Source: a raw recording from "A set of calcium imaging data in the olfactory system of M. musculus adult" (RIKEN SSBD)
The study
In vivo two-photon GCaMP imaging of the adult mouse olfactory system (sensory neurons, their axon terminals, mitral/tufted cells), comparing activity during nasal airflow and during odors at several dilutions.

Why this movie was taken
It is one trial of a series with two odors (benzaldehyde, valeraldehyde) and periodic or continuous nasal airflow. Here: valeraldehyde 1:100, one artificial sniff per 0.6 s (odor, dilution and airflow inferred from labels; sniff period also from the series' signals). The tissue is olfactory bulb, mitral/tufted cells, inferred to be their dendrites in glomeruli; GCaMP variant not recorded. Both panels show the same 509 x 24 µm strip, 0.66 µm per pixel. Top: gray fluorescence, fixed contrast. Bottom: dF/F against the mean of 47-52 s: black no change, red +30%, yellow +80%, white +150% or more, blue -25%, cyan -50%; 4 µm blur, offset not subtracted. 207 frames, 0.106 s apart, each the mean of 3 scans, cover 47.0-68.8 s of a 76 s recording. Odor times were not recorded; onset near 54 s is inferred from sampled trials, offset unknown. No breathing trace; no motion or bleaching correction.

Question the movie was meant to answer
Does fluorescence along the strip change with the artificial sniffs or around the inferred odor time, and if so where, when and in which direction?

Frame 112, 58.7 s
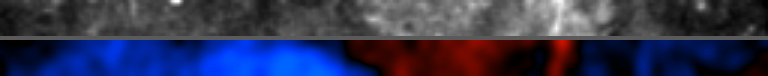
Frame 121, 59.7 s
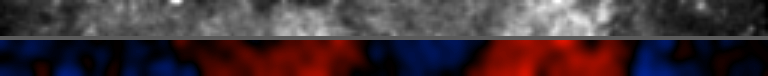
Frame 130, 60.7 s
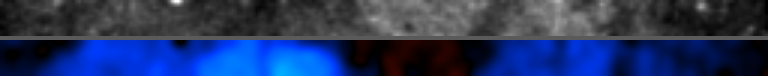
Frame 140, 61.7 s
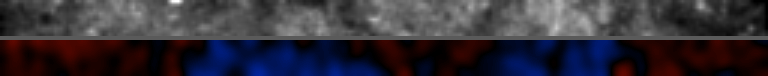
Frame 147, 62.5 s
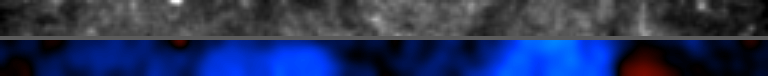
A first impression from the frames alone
Second patch misses one sniff just as the odor probably ends, then returns at full size. At 60.8-61.0 s the first and fourth patches peak at nearly 20% above the mean, but the second climbs only to about 15% below and then sinks to 33% below at 61.3 s, its deepest low. On the next sniff it reaches 19% above. A timing change of under 0.1 s cannot skip a 0.6 s cycle. The air pulse did reach the nose, since neighbours responded. Candidates, all inferred, are an offset inhibition lasting about one sniff, receptors briefly refractory as odor clears, or lateral inhibition from the first patch, which is released and overshoots in the same sniff.

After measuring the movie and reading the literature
One glomerulus skips a sniff as odor ends
Around the time a smell probably ends, one of four patches of the mouse olfactory bulb mostly skips one sniff in one trial and about half-skips it in a second, while its neighbours respond; a short after-suppression is the likeliest cause but was not proved.

What cannot be settled comes first: no valve signal or sensory-terminal recording exists, so neither the exact odor end nor the cause is tested. A simple model also failed. Adding the continuous-flow offset course to the normal air rhythm barely improved the fit in trial 102 and worsened it in 103.

What is seen is solid. Mitral/tufted calcium in the second patch follows every air pulse before odor (swing 0.89 ± 0.06). Near 60.6-61.3 s in trial 102 it mostly skips one: swing 0.28, peak -0.30, then -0.66, the clip's lowest value. Patches 1 and 4 respond in that cycle, and patch 2 is full size on the next. In trial 103 the same sniff is about half missed (0.49 against 0.91). So the event occurs in 2 of 2 valeraldehyde periodic trials and 1 of 4 patches. None of 49 air-only peaks fails this way. Movement does not explain it, and neither does the three-scan averaging or frame timing: a normal sniff resampled at its worst phase with extra averaging keeps a swing of at least 0.78. The excerpt was cut by time and does not alter these frames.

It is not unique to odor end. Shortly after odor onset another sniff is missed in both trials (swings 0.22 and 0.41).

Two results favour a short after-suppression. In the one continuous-flow valeraldehyde trial the patch is excited by odor pulses, then falls below its air baseline for about a second and rebounds. And in the failed sniff the early, odor-phase peak is gone, leaving a small bump in step with the neighbours.

Several results do not. With periodic air, 0 of 10 odor sniffs per trial exceed the usual air peak, so odor drive there is inferred. The continuous-flow undershoot is deepest when periodic trials have already recovered. Patch 1 is also suppressed by odor yet recovers without a gap. Residual odor, or a flow disturbance at valve switching that touches some glomeruli, remains possible. Patch 1 as inhibitor is unlikely: it is as large on later sniffs, when patch 2 is normal.

I put about 50% on suppression outlasting the odor-linked response in this one glomerulus; receptor or bulb origin is untested. Benzaldehyde trials cannot test it because the patch stays silenced.

The record has no paper text, and the probable source, Iwata et al. 2017, could not be opened. The nearest opened paper, PMC3578271, reports offset and inhibited responses in bulb cells. What may be new is the one-sniff gap, in one glomerulus and two trials.

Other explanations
1. Residual odor in the failed sniff, suppressing the air response while too dilute to excite: about 20%. Would also explain a graded miss and the onset miss. Patch 1's full recovery argues against, but sensitivities differ; benzaldehyde visibly lingers for seconds in 98 and 99.

2. Flow or odor-arrival disturbance at valve switching, affecting some glomeruli: about 12%. For: misses occur at both transitions, and in 98 the patch 1 interval at odor end lengthens to about 0.9 s (60.5 to 61.4 s). Against: patches 1 and 4 keep phase and respond in 102 and 103; trial 100 undershoots without a pulse.

3. Lateral inhibition from patch 1: about 8%. Patch 1's peak in the failed sniff (+0.36) is no larger than in the next (+0.37, +0.43) when patch 2 is full size, and trial 100 undershoots with about +0.2 change in patch 1. Patch 1 does rise from about -0.04 to +0.36 in exactly that sniff, so a response to the change itself is not excluded. Unseen glomeruli are not excluded.

4. Timing shift alone: about 5%. A 60-70 ms delay cannot remove most of a swing; the bump is present at air phase but small.

5. Motion, sampling, averaging, bleaching, display scaling: about 2%. Axial focus was not measured directly; a focus change confined to patch 2 for one sniff in two trials is implausible.

6. Random missed sniff: about 1%; 0 of 49 air-only peaks fail.

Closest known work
Nearest opened: PMC3578271 (passages). Mouse bulb OFF responses in 3% of responding juxtaglomerular cells and 2% of glomerular regions, INHIBITED in 12% and 11%. Same: activity tied to odor offset. Differs: calcium increases at offset, not a missed air-driven sniff in mitral/tufted signal. Left as new: the one-cycle gap, in one glomerulus, in two trials.
- PMC8127944 (passages): mitral/tufted glomerular calcium in plumes; analyses 1 s after the plume because inhibition can cause rebound. Same: post-odor rebound idea. Differs: no single-sniff gap in passages read.
- PMC6597857 (passages): artificial inhalation; suppression linked to odor and to clean air. Differs: no first odor-free sniff in passages read.
- PMC4585128 (passages): peripheral habituation lasting minutes after 30 s odor. Differs: time scale and odor probe.
- PMC7378796 (passages): sniff locking of sensory and mitral/tufted cells. Differs: no offset test in passages read.
- PMC3610170 (passages): apparent offset responses from sniff bursts in awake mice. Differs: regular artificial sniffs here.
- PMC7335155 (passages): antagonism and inhibition in sensory neurons. Differs: mixtures.
- PMC5457525 (not opened, abstract only): ON and OFF ensembles in an insect antennal lobe.

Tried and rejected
- Additive model, air rhythm plus trial 100's offset course: failed; probability of the main account lowered from 75% to about 50%.
- Motion on three regions with planted-shift control; columnwise test.
- Sampling and extra-averaging bound; bottom-panel re-read.
- Search for a jump in the sniff clock: one period (0.5986 s) was used for the air-only stretches before and after odor in 102 and 103, and patches 1 and 4 keep phase.
- Benzaldehyde offset as control: unusable for patch 2; the lengthened patch 1 interval in 98 was not resolved.
- Sensory terminal against tuft comparison, valve alignment and varied offset phase: cannot be run with these files.
- Last literature search refused for quota.

